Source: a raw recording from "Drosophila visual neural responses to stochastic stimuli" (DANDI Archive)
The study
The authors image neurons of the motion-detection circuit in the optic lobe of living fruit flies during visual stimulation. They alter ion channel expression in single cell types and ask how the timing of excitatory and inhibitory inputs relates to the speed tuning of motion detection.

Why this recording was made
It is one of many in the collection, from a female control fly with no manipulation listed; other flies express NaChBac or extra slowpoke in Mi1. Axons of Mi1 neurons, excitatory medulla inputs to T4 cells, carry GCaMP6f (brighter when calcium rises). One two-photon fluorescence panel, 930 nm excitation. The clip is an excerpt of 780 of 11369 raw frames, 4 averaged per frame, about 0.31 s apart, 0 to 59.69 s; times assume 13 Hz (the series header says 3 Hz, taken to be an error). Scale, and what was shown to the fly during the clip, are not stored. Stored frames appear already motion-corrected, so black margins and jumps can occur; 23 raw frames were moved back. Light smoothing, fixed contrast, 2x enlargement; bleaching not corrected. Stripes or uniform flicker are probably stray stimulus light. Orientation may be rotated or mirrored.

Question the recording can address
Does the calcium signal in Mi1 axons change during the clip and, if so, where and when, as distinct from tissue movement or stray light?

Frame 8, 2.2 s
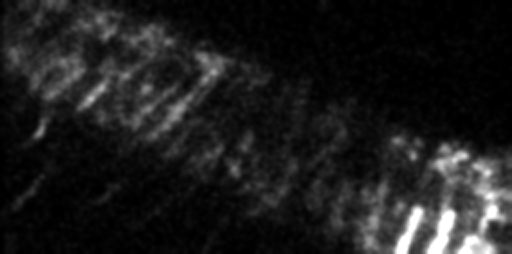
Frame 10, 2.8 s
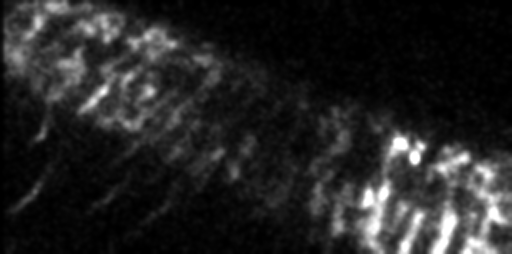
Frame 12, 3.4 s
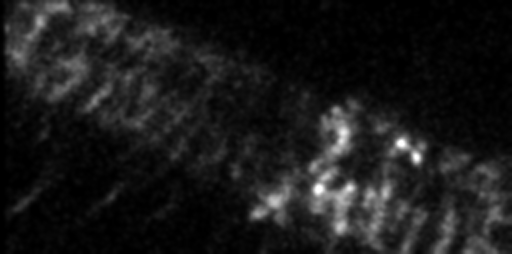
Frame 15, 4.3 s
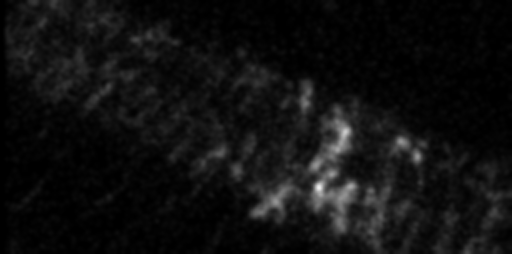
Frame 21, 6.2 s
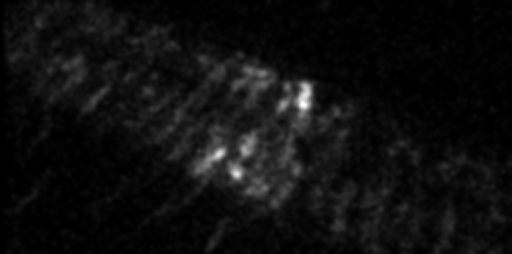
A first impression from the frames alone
Two active zones of Mi1 columns seem to move as one rigid pattern that runs, pauses and reverses. Seen: the same pairing appears in both directions of travel. Lower-end thick axons and the opposite-end arbors nearest the middle are active together at 2.2 s and again at 12.6 s. The two lower-end swellings pair with arbors farther out at 2.8 s and at 11.1-11.7 s. Both zones shift the same way within each pass: one way from 2.2 to 4.3 s, the other from 12.0 to 13.5 s. Between passes activity dwells in place: the middle plateaus at about 5.5-6.8 s and the lower end builds at about 9.5-11.1 s. Known: Mi1 is retinotopic and depolarizes to local light increments. Inference: one spatially periodic or fixed scene displaced by an irregular velocity would explain sweeps, pauses and reversal together. This fits a collection of stochastic stimuli better than independent local flicker or calcium spreading between cells. The pause could also be a slowly decaying response.

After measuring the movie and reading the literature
Two Mi1 patches shift together, roughly, then return
In the first 14 seconds of one recording, two separate patches of active Mi1 neurons shift the same way along a fly's visual map, the middle lights up for about four seconds, and the patches later shift back, probably because of what the fly was shown, though they do not follow one fixed moving pattern exactly.

Mi1 neurons tile the fly's medulla in a map of visual space, so a bright feature moving past the eye should light successive columns. The first reader proposed that, in the first 14 s of one movie, two active zones were one rigid pattern that ran, paused and reversed. The decisive test, a stimulus log, is not stored.

Evidence against strict rigidity comes first. Zone displacements agree within 5 of 56 bins in 13 of 25 flank-active frames, and 7 of 25 differ by at least 14; near frames 31-34 the left end is lit while the right is dark. On the return pass the outward template does not clearly beat nulls that keep temporal continuity (0.49 against 0.47; 0.42 against 0.50). Components that do not move at all predict the left zone from the right in frames 8-15 better than the moving template (0.76-0.89 against 0.53).

What remains is real. Both zones shift the same way at 2.2-3.4 s; the middle stays bright until about 9 s; then the zones reappear and shift back by 13.5 s, the right one in a step. Tissue moves no more than 2-4 display pixels. Held-out prediction across the band reaches 0.56, against at most 0.05 for rotated halves, and the return template predicts the outward pass at 0.73 and 0.59, above continuity-keeping null maxima of 0.54 and 0.43. So coordination is supported for the outward pass, and weakly for the return.

Processing could contribute in part. Motion correction and lost margins spoil the lower-right bins in frames 1-6 and 22-29, which were masked. Averaging four raw frames hides fast motion and could make steps look smooth, or the reverse. The clip starts mid-session, so only one pass each way is seen. None of these would create ordered same-direction shifts in fixed tissue.

At frame 46, scattered light doubles in dark regions. Afterwards left and right flicker together at zero lag with a nearly silent middle. That suggests a stimulus switch, and shows that left-right pairing alone is not evidence of motion. One of five other movies shows plain sweeps in each direction; none of five shows run, pause and reversal.

The best account is ordinary: Mi1 columns following a structured stimulus that moved or stepped, with a hold that fits the reported Mi1 plateau to sustained light (PMC13211874). Separate epochs are at least as likely as one irregular trajectory. The cause is inferred, and the source paper could not be opened.

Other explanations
1. Separate epochs or stepped patterns (different direction or bar sets, with a hold). FOR: right zone steps in frames 40-41; jumps of about 18 bins in frames 7-8; zone mismatch in 31-34; rec_15983040 has discrete sweep epochs. AGAINST: return template transfers to the outward pass. About 0.5; a sub-case of the stimulus explanation.

2. Static zones switching on and off. FOR: non-moving components predict left from right in frames 8-15 at 0.76-0.89, above the moving template's 0.53; left-right co-activation persists without travel after 15 s. AGAINST: ordered centroid shifts within passes; moving template better left-to-right in 8-15 (0.72 against 0.38-0.53) and in cross-validation (0.44 against 0.27-0.33). About 0.2.

3. Slow decay as the cause of the plateau. AGAINST: it rises from frame 17 to 24 and lasts about 4 s, too long for GCaMP6f decay (established knowledge); Mi1 shows a sustained plateau to held light (PMC13211874). About 0.1.

4. Tissue motion, focus or registration. AGAINST: a check. Focus was not measured directly. Lost margins coincide with middle-dominant frames, perhaps registration misled by activity (inference). About 0.02.

5. Stray light. AGAINST: 2-3 grey levels in dark regions while tissue saturates locally. About 0.01.

6. Calcium spreading between cells. AGAINST: distant zones shift together and later shift back. About 0.02.

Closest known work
Nearest: PMC13211874 (opened, passages). GCaMP6f two-photon imaging of Mi1 axon terminals; a transient then sustained plateau to a light step; receptive fields mapped with ternary noise bars. Same cell type, compartment and sensor, and it covers the plateau; no population travelling pattern in the passages read. What is left as new is only a description of one excerpt, not a mechanism.

PMC6884396 (opened, passages): 5-degree bar stimuli in blocks repeating around the screen, and a model analysis of rigidly translating scenes with Gaussian velocities; fly turning behaviour, no Mi1 imaging.

PMC11450186 (opened, passages): calcium imaging of L2, L3, Tm and T4/T5 cells to moving gratings and edges; not Mi1 in the passages read.

PMC3466426 (opening of abstract only, not opened): blowfly medulla ensembles imaged during brightness and motion stimuli; different species and dye labelling.

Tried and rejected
Comparison with a stimulus log: required by the claim, cannot be run. Finer timing than 0.31 s: 4 raw frames are averaged, so a fast drifting grating could be blurred or aliased; not testable here. Image motion: landmark registration with an imposed-shift control; whole-frame phase correlation in cropped frames was not relied on. Free period: 110 bins also fits. Static NMF at ranks 1-5, rotated, permuted and autocorrelation-keeping nulls; for frames 8-15 only 5 circular shifts exist, too few for a test. Trial periodicity in this movie's late phase: no clear 31-33 frame peak. Late-phase travel: lags are zero.

